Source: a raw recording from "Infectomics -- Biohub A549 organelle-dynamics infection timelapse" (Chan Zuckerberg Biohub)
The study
The archive films live A549 human lung adenocarcinoma cells carrying fluorescent reporters on a correlative label-free and light-sheet microscope (Mantis). With this marker, three conditions were filmed, 81 fields each: uninfected (well B2), dengue virus at MOI 5 (B3) and Zika virus at MOI 5 (B4). The collection pairs label-free and fluorescence images of cells over the course of infection.

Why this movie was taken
It is one of many fields of the Zika well, B4, not chosen for what it shows, so it may be uneventful. Left: fluorescence, green = CAAX-mScarlet (plasma membrane), magenta = H2B-IFP (nucleus). Right: label-free phase of the same field, one plane. No channel reports which cells are infected. There are 11 frames, 120 min apart, from 5 h to 25 h after infection (taking the archive's 'hours post perturbation' as the first frame); virus was added before filming. Scale 0.260 µm per pixel. Fluorescence is a projection that may not span the cells' whole depth, shown at fixed contrast with gamma 0.7; the brightest parts can saturate. Bleaching, drift and focus are uncorrected. Fields of one well can overlap, so they are not independent replicates.

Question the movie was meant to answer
Do the shape, membrane, nuclei, number or position of cells in a Zika-exposed well change between 5 and 25 h, and if so how and when?

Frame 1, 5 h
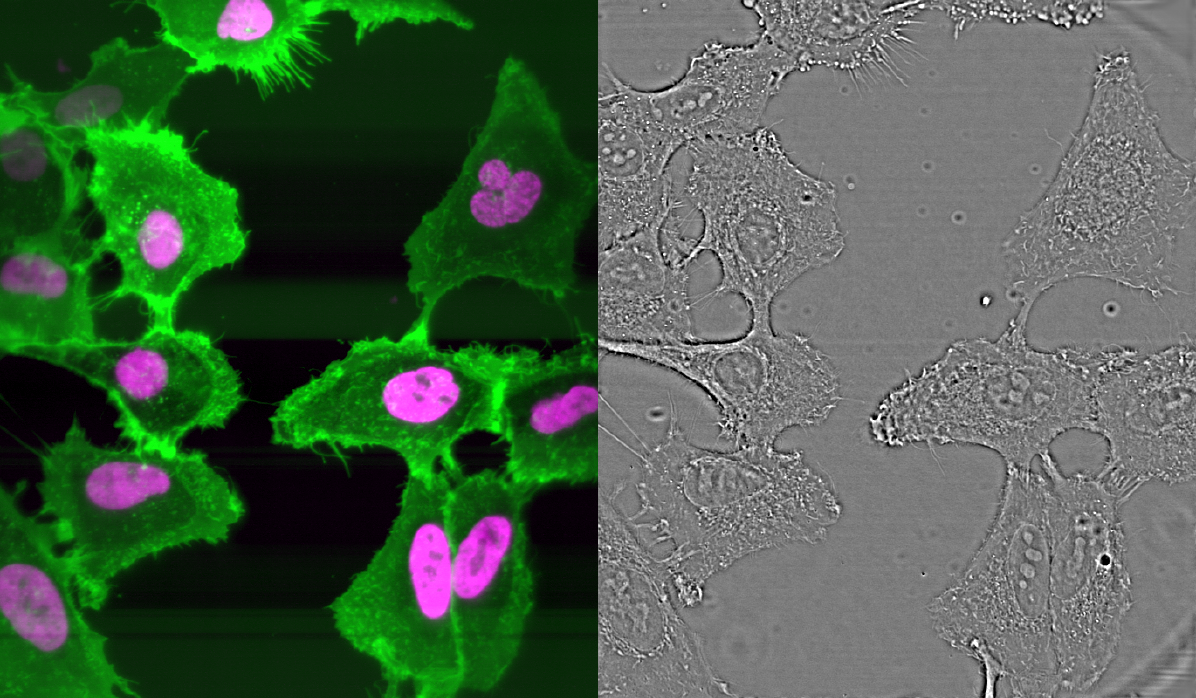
These are A549 cells, an epithelial-like lung carcinoma line that spreads on the substrate, crawls and keeps contacts with its neighbours. CAAX-mScarlet is lipid-anchored to the inner face of the plasma membrane, so it outlines the edge, protrusions and folds, while H2B-IFP sits in nucleosomes and reports chromatin. In other work, Zika virus enters by endocytosis, fuses in acidified endosomes and replicates on remodelled ER near the nucleus; progeny release, vacuolation and death usually come many hours later. The experiment asks whether such damage appears by 25 h, but no marker tells infected cells from uninfected ones.

At 5 h the cells look healthy and adherent. About 13 nuclei lie in a sparse, open layer, and cells stay joined by narrow membrane bridges. Their margins carry filopodia or retraction fibres, and brighter CAAX signal at rims and contacts probably reflects folded or overlapping membrane. H2B is excluded from nucleoli, which phase also shows, and no nucleus has condensed mitotic or fragmented apoptotic chromatin. Two cells with elongated nuclei abut along a straight border and may be sisters. One well-spread cell has a three-lobed nucleus or several nuclei, probably from an earlier faulty division, common in cancer lines. Large vacuoles, rounding and blebbing are absent, as expected this early, whether or not virus has entered.

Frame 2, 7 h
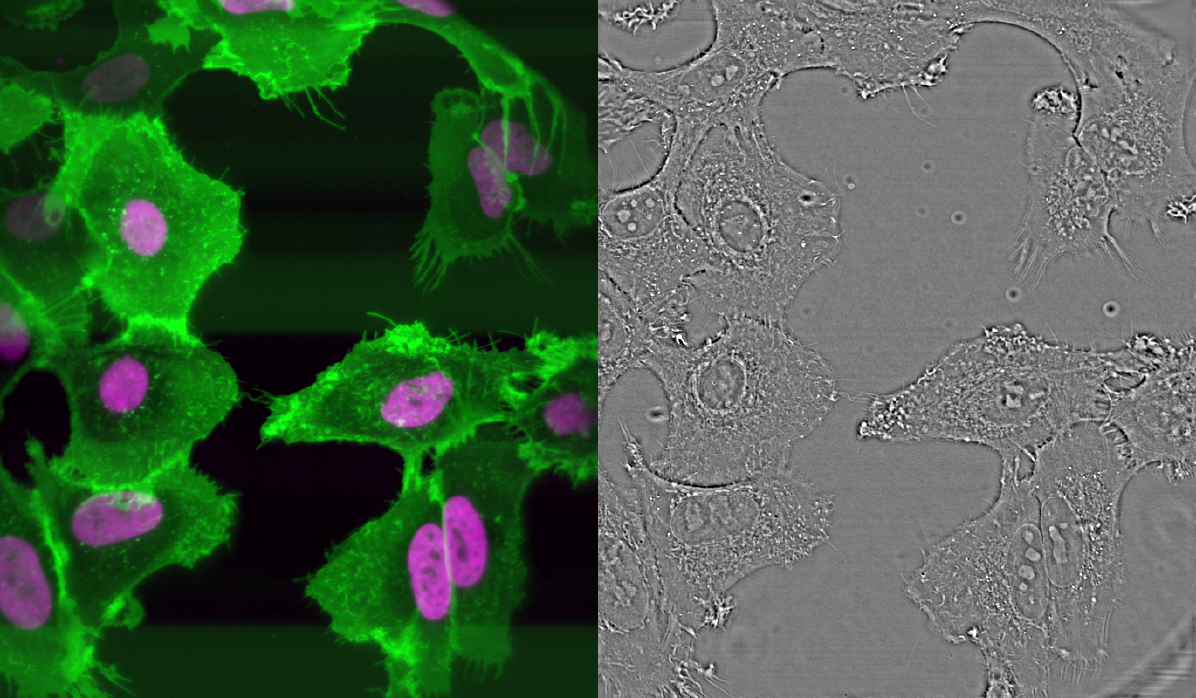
The cells are still crawling and remodelling contacts, with no visible damage. In the left-hand group they have spread, and narrow bridges have become broad CAAX-rich seams, probably through lamellipodial advance and adhesion along the new borders. Across the gap, fine filopodia link one of these cells to the pointed tip of the central cell.

The large cell with the lobed nucleus has given up its tether to the central cell. Its former site now holds two smaller nuclei with membrane between them, and long retraction fibres along the withdrawn edge. The two nuclei together cover about the area of the lobed one and carry roughly its H2B, allowing for the dimming of every nucleus, and both cells share its unusually faint CAAX. They are therefore probably sisters, from a division or the parting of an already double nucleus; no mitotic figure was caught in the two-hour gap, so a neighbour moving in remains possible. The central cell carries a bright membrane tuft near the lost tether, probably ruffling or recoiled membrane.

The abutting pair has kept its straight border while its nuclei became more parallel. No chromatin is fragmented, and dimmer H2B in several nuclei may be bleaching or focus. This motility is ordinary for A549 and need not reflect Zika.

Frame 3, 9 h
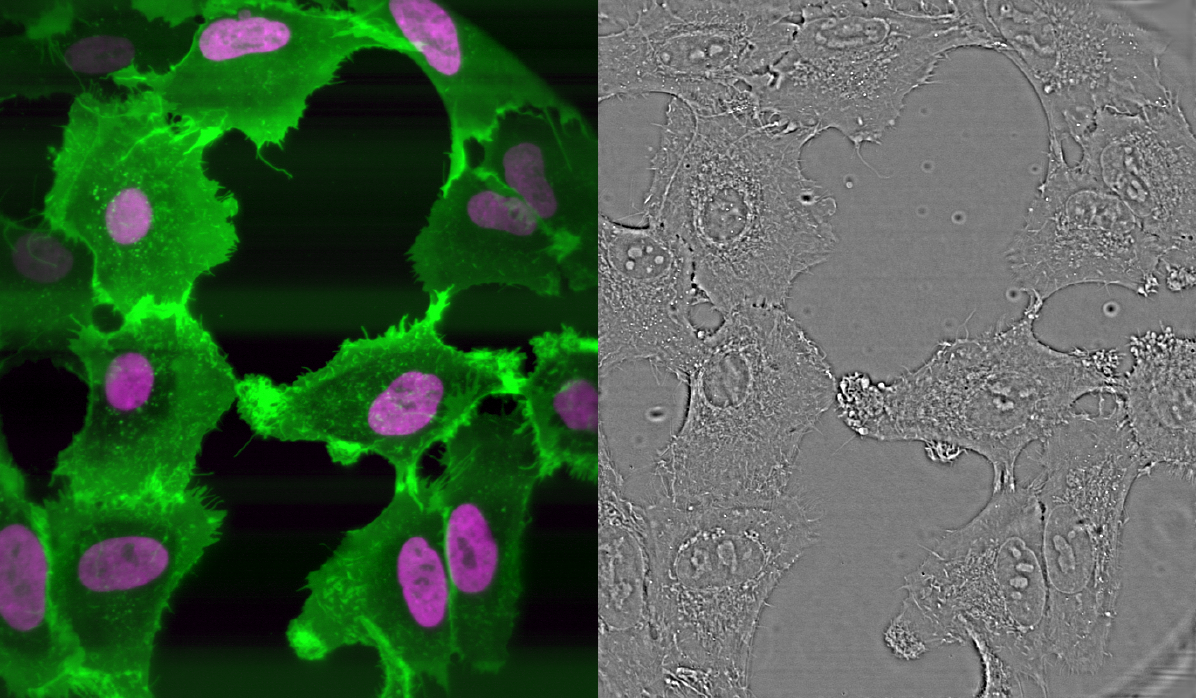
The cells are closing their open spaces by crawling and by making new contacts. The upper cells have advanced into the gap, carrying their nuclei with them, and one now meets the upper-left cell along a CAAX-rich, folded seam. The upper-right pair has replaced its retraction fibres with a broader lamella and extended downward to touch the central cell, restoring a bridge there. Contact is also being lost: on the left, a neighbour has withdrawn, leaving a small hole beside the persisting seam.

The central cell's pointed tip has bunched into a tuft of fine folds and fingers against the cell it had reached with filopodia. Smaller tufts have formed on its lower edge and on one member of the abutting pair. Their texture suggests ruffled or collapsed protrusions, perhaps stalled lamellipodia, rather than the smooth spherical blebs of apoptosis. Nuclei remain smooth and uncondensed with clear nucleoli, so these tufts are not evidence of Zika damage.

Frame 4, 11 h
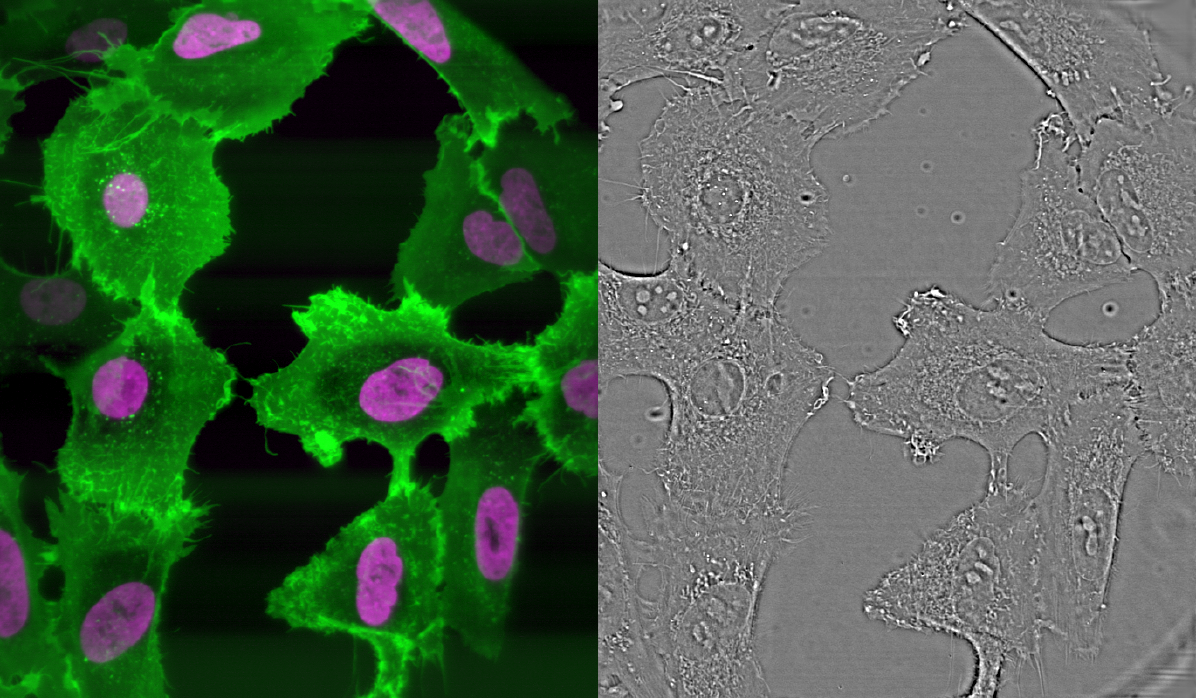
The cells are still cycling between ruffling, spreading and retraction, and the tufts seen at 9 h now look largely reversible. The central cell has flattened its bunched left tip into a lamella, leaving only thin fibres to its left neighbour, and has pushed a broad, ruffled protrusion into the open gap. The lower cell's tuft has likewise spread into a pointed, ruffled margin. Such recovery favours stalled protrusions over injury; local Rac-driven actin assembly is a probable cause. The tuft under the central cell persists.

Contacts are holding while cell bodies shift beneath them. In the abutting pair the nuclei have moved well apart, yet the two cells still meet along a straight CAAX-rich border, broken only by a small hole; nuclear repositioning has not cost them their adhesion. In the upper-right pair, the nuclei now lie on either side of a CAAX-rich seam, which confirms two cells. The small hole in the left group has closed.

CAAX puncta around two left-hand nuclei are probably endosomal or Golgi membrane and do not identify infection. Chromatin remains uncondensed, with no rounding or obvious vacuolation.

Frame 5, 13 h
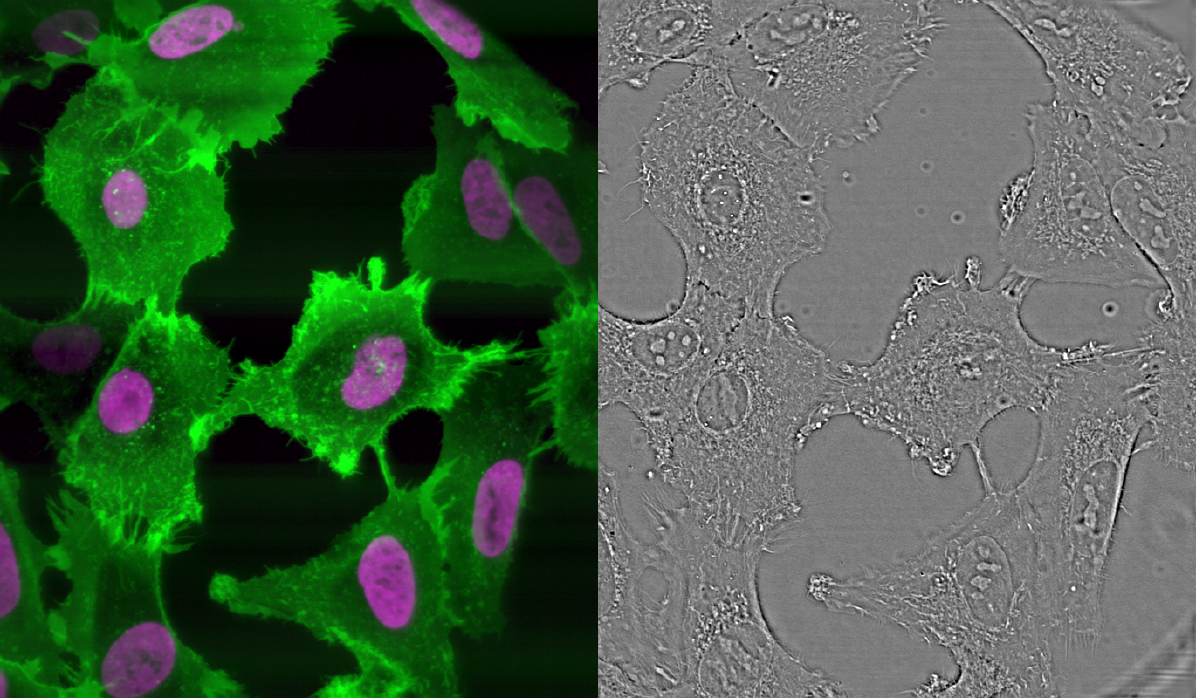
The central cell is redistributing its attachments rather than simply spreading. It has rebuilt a broad membrane bridge to its left neighbour, where only fine fibres remained at 11 h. Meanwhile its bridge to the lower cell has thinned to a tether, and its right side now holds on by a narrower arm and taut fibres as the neighbour there drew back. This probably reflects new adhesion on one side and actomyosin tension stretching the others. Its nucleus has turned and looks smaller, with CAAX puncta lying over it and phase detail obscured, so the cell body may have thickened; its chromatin shows no clear mitotic condensation or fragmentation.

The lower cell has extended its pointed margin into a long process with a knobbed, ruffled tip, while its indented nucleus has become a smooth oval, perhaps as local squeezing eased. The tuft beneath the central cell persists, unlike the others.

No nucleus has visibly divided, and no cell has rounded up or died. Zika-specific damage is still not evident.

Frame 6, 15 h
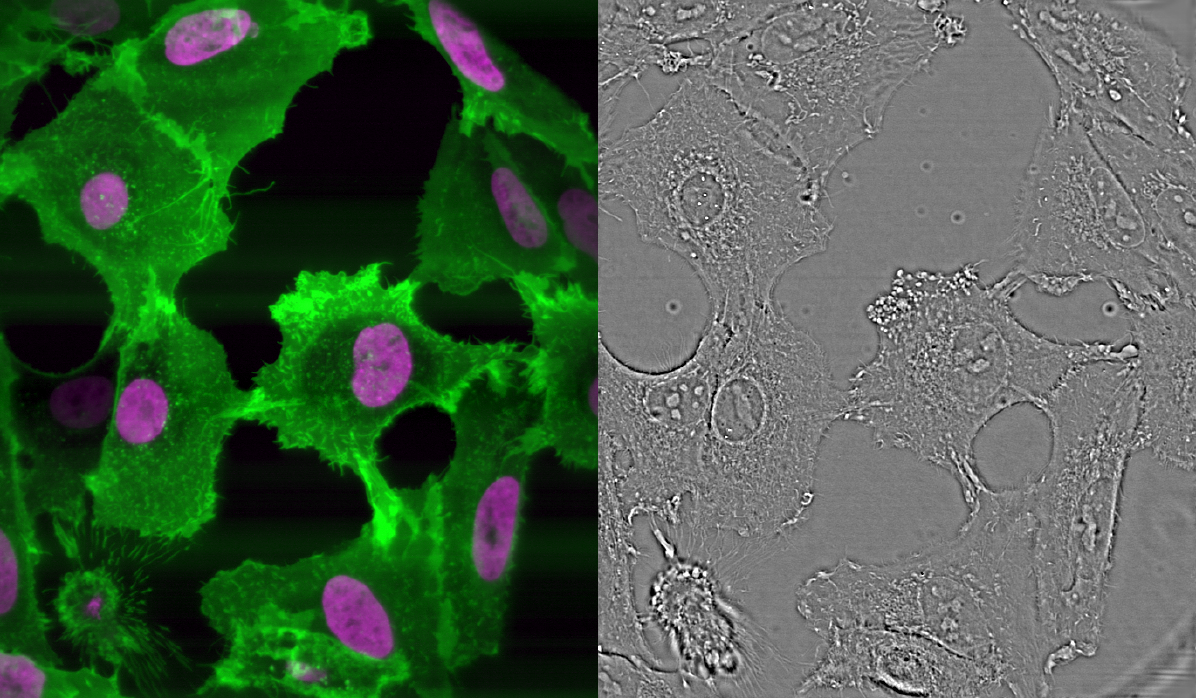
The main change is that one cell in the lower-left group has rounded up, the first to do so. It has pulled its body into a compact, two-lobed, high-contrast mound; a ring of CAAX surrounds a small H2B patch, and retraction fibres radiate from it. It is probably the neighbour that was spread here at 13 h. Mitotic rounding is the likelier reading: dividing cells in uninfected wells show the same fibres, rough body and small H2B patch, probably because the projection catches only the base of a tall cell. No plate or separating chromosomes can be seen, so apoptosis or detachment is not excluded, and neither outcome would by itself implicate Zika.

A second, spindle-shaped cell has thickened where it abuts the lower cell. Phase shows a whole oval nucleus inside it, so its small H2B patch is probably a partial view of a raised nucleus, and not condensed chromatin.

The other cells keep remodelling. The lower cell has replaced its knobbed process with a broad lamella, while the central cell's thin tether has become a thick CAAX-rich bridge, and its persistent tuft has gone. That cell's upper margin now carries clustered, rounded protrusions that look more bleb-like than earlier ruffles, but its nucleus looks larger and is uncondensed, arguing against death.

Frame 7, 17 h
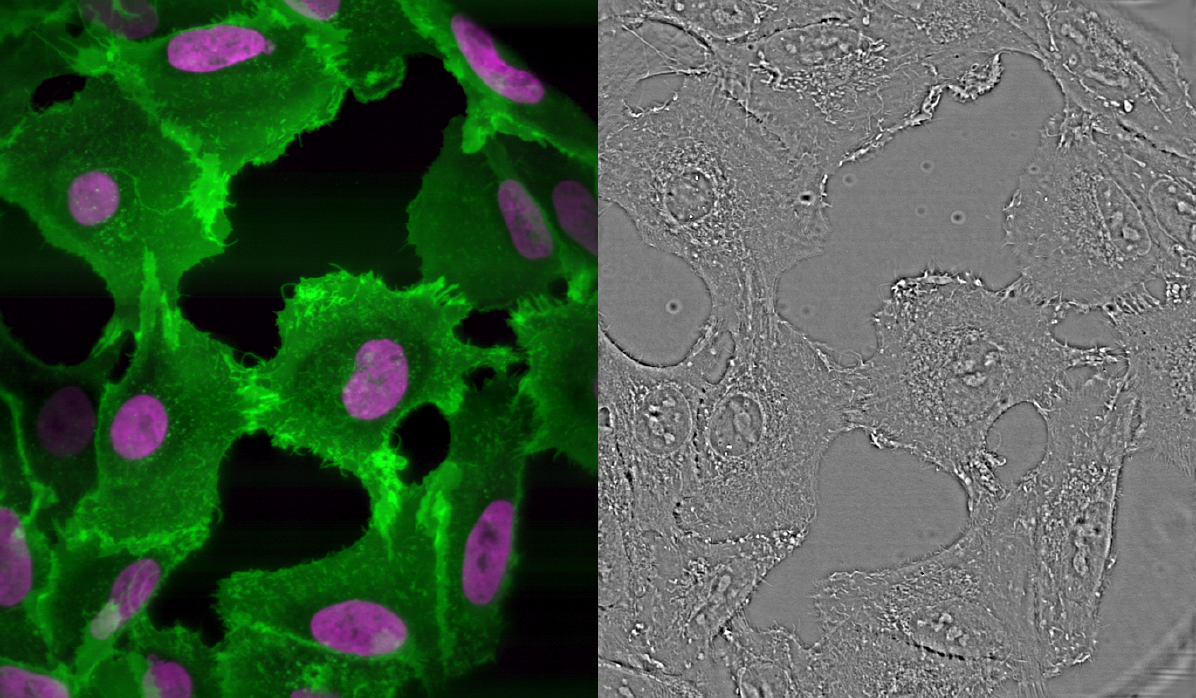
The rounded lower-left cell has not left a corpse. Flat, spread cells now fill its site, with an elongated nucleus where the mound stood and a second new nucleus just below, which carries a small bud; neither is fragmented. This makes division the best reading: the uncut daughter nucleus covers about 175 µm², against about 285 µm² for the nucleus that lay here at 13 h, and uninfected cells likewise go from rounded to two flat daughters within one two-hour interval. The daughters probably re-spread along the old retraction fibres. Neither metaphase nor cytokinesis was caught, so a detached cell replaced by neighbours is less likely but possible. The spindle-shaped cell has flattened, with a nucleus partly inside the field edge and no sign of condensation.

The central cell has flattened its bleb-like upper margin into fine ruffles and finger-like folds, so that blebbing was reversible and not a step toward death. It has spread toward the upper-right neighbour, whose lamella advanced to meet it, shrinking the hole between them; its left contact has also broadened.

Nuclei remain uncondensed and phase shows no obvious large vacuoles, so Zika damage is still not evident at 17 h.

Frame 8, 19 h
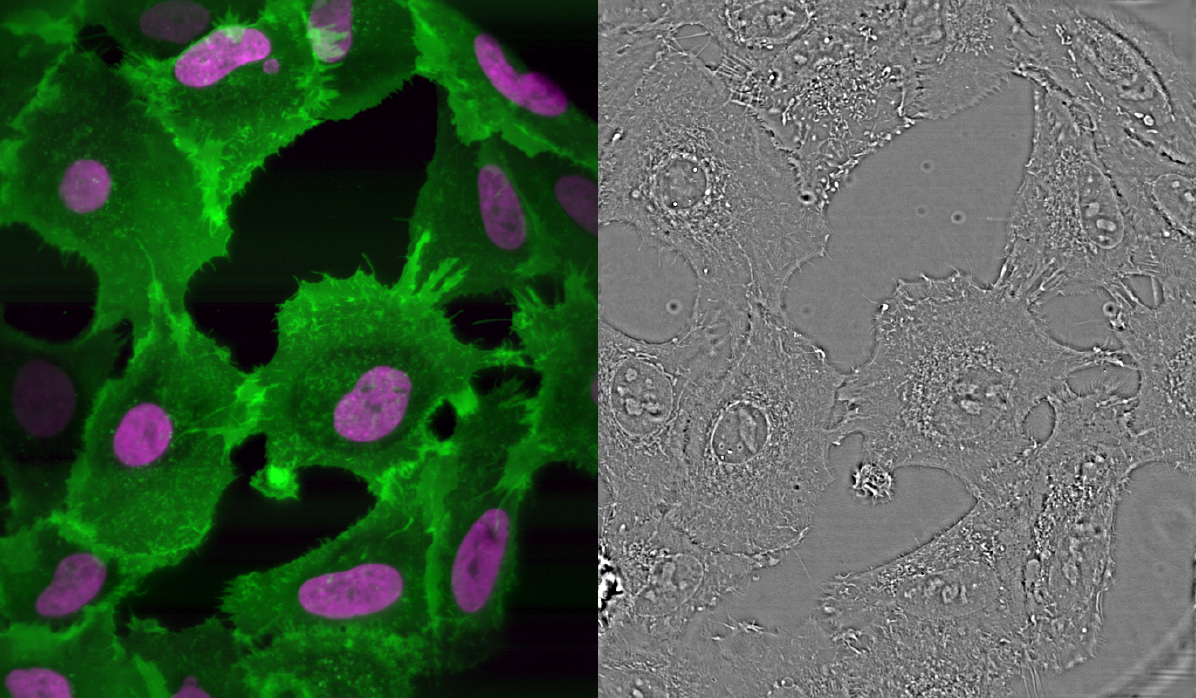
The cells are mostly extending and relaxing margins as before, with no general damage. The central cell has smoothed its upper folds into a thinner, scalloped edge, and the upper-right cell has reached it with CAAX-rich fingers while drawing its free side into a taut, straight border. The small hole below the central cell's nucleus has narrowed as the bordering cells spread.

The central cell's lower edge now carries a compact, ruffled knob, bright in CAAX and rough in phase. It contains no visible H2B, so it is probably a collapsed protrusion or a membrane fragment rather than a whole cell; earlier tufts were reversible.

The upper cell's nucleus has bent, and its small terminal bud now lies as a separate H2B spot, resembling a micronucleus, though a thin link could be missed. Such defects are common in cancer lines. At the lower-left field edge, a high-contrast mass in phase suggests a rounding cell, either mitotic or dying. Neither finding identifies Zika infection.

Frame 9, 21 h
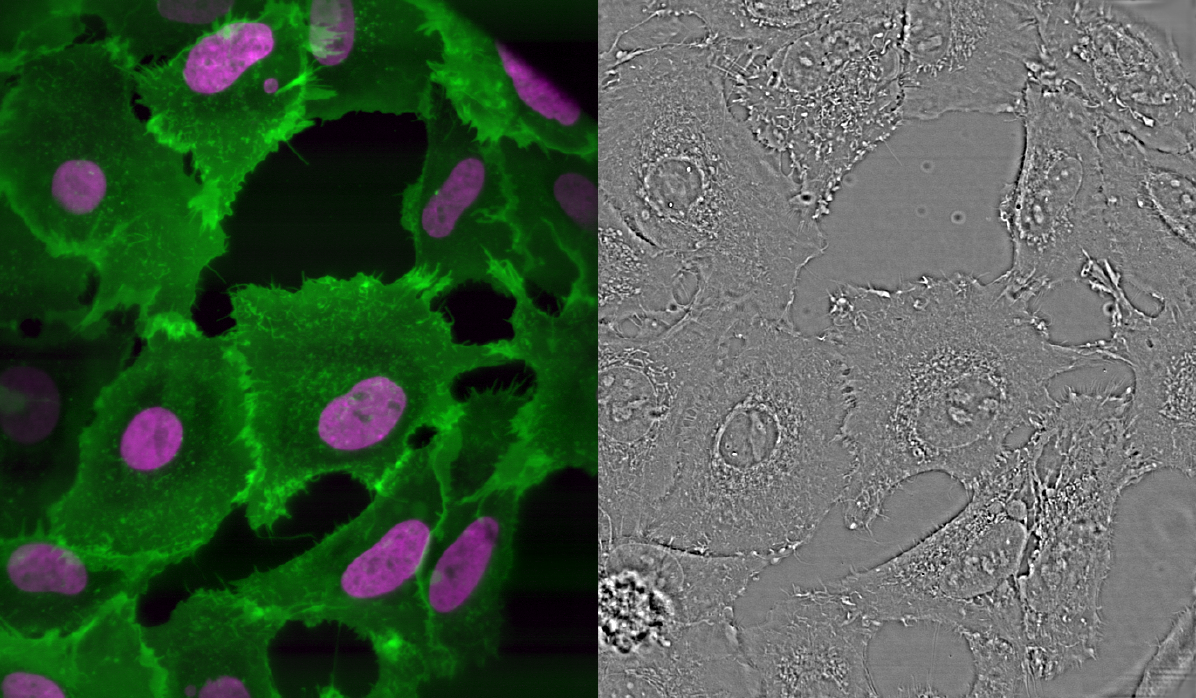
The central cell has traded its narrow bridges for a long border with its left neighbour. It has spread outward along its upper and left sides, and a continuous, interdigitated CAAX-rich seam now joins the two cells. Its ruffled knob has opened into a fingered lobe at the lower margin, which supports a collapsed protrusion rather than a detached fragment. Protrusion and adhesion also nearly close the gap in the left-hand group.

Below, the lower cell's nucleus has turned and moved against its neighbour's, leaving only a thin membrane line between them, while a new hole has opened beneath it, probably as contacts pulled apart. The upper cell's separate H2B spot persists, strengthening the micronucleus reading, while its main nucleus has straightened.

The rough, clustered phase mass at lower left shows more fully but has no matching rounded CAAX body or condensed H2B; flat cells and smooth nuclei occupy that area. This weakens the mitotic reading of 19 h: a dead, detached cell or debris above the layer is more likely. It does not establish Zika killing, and the attached cells still look healthy.

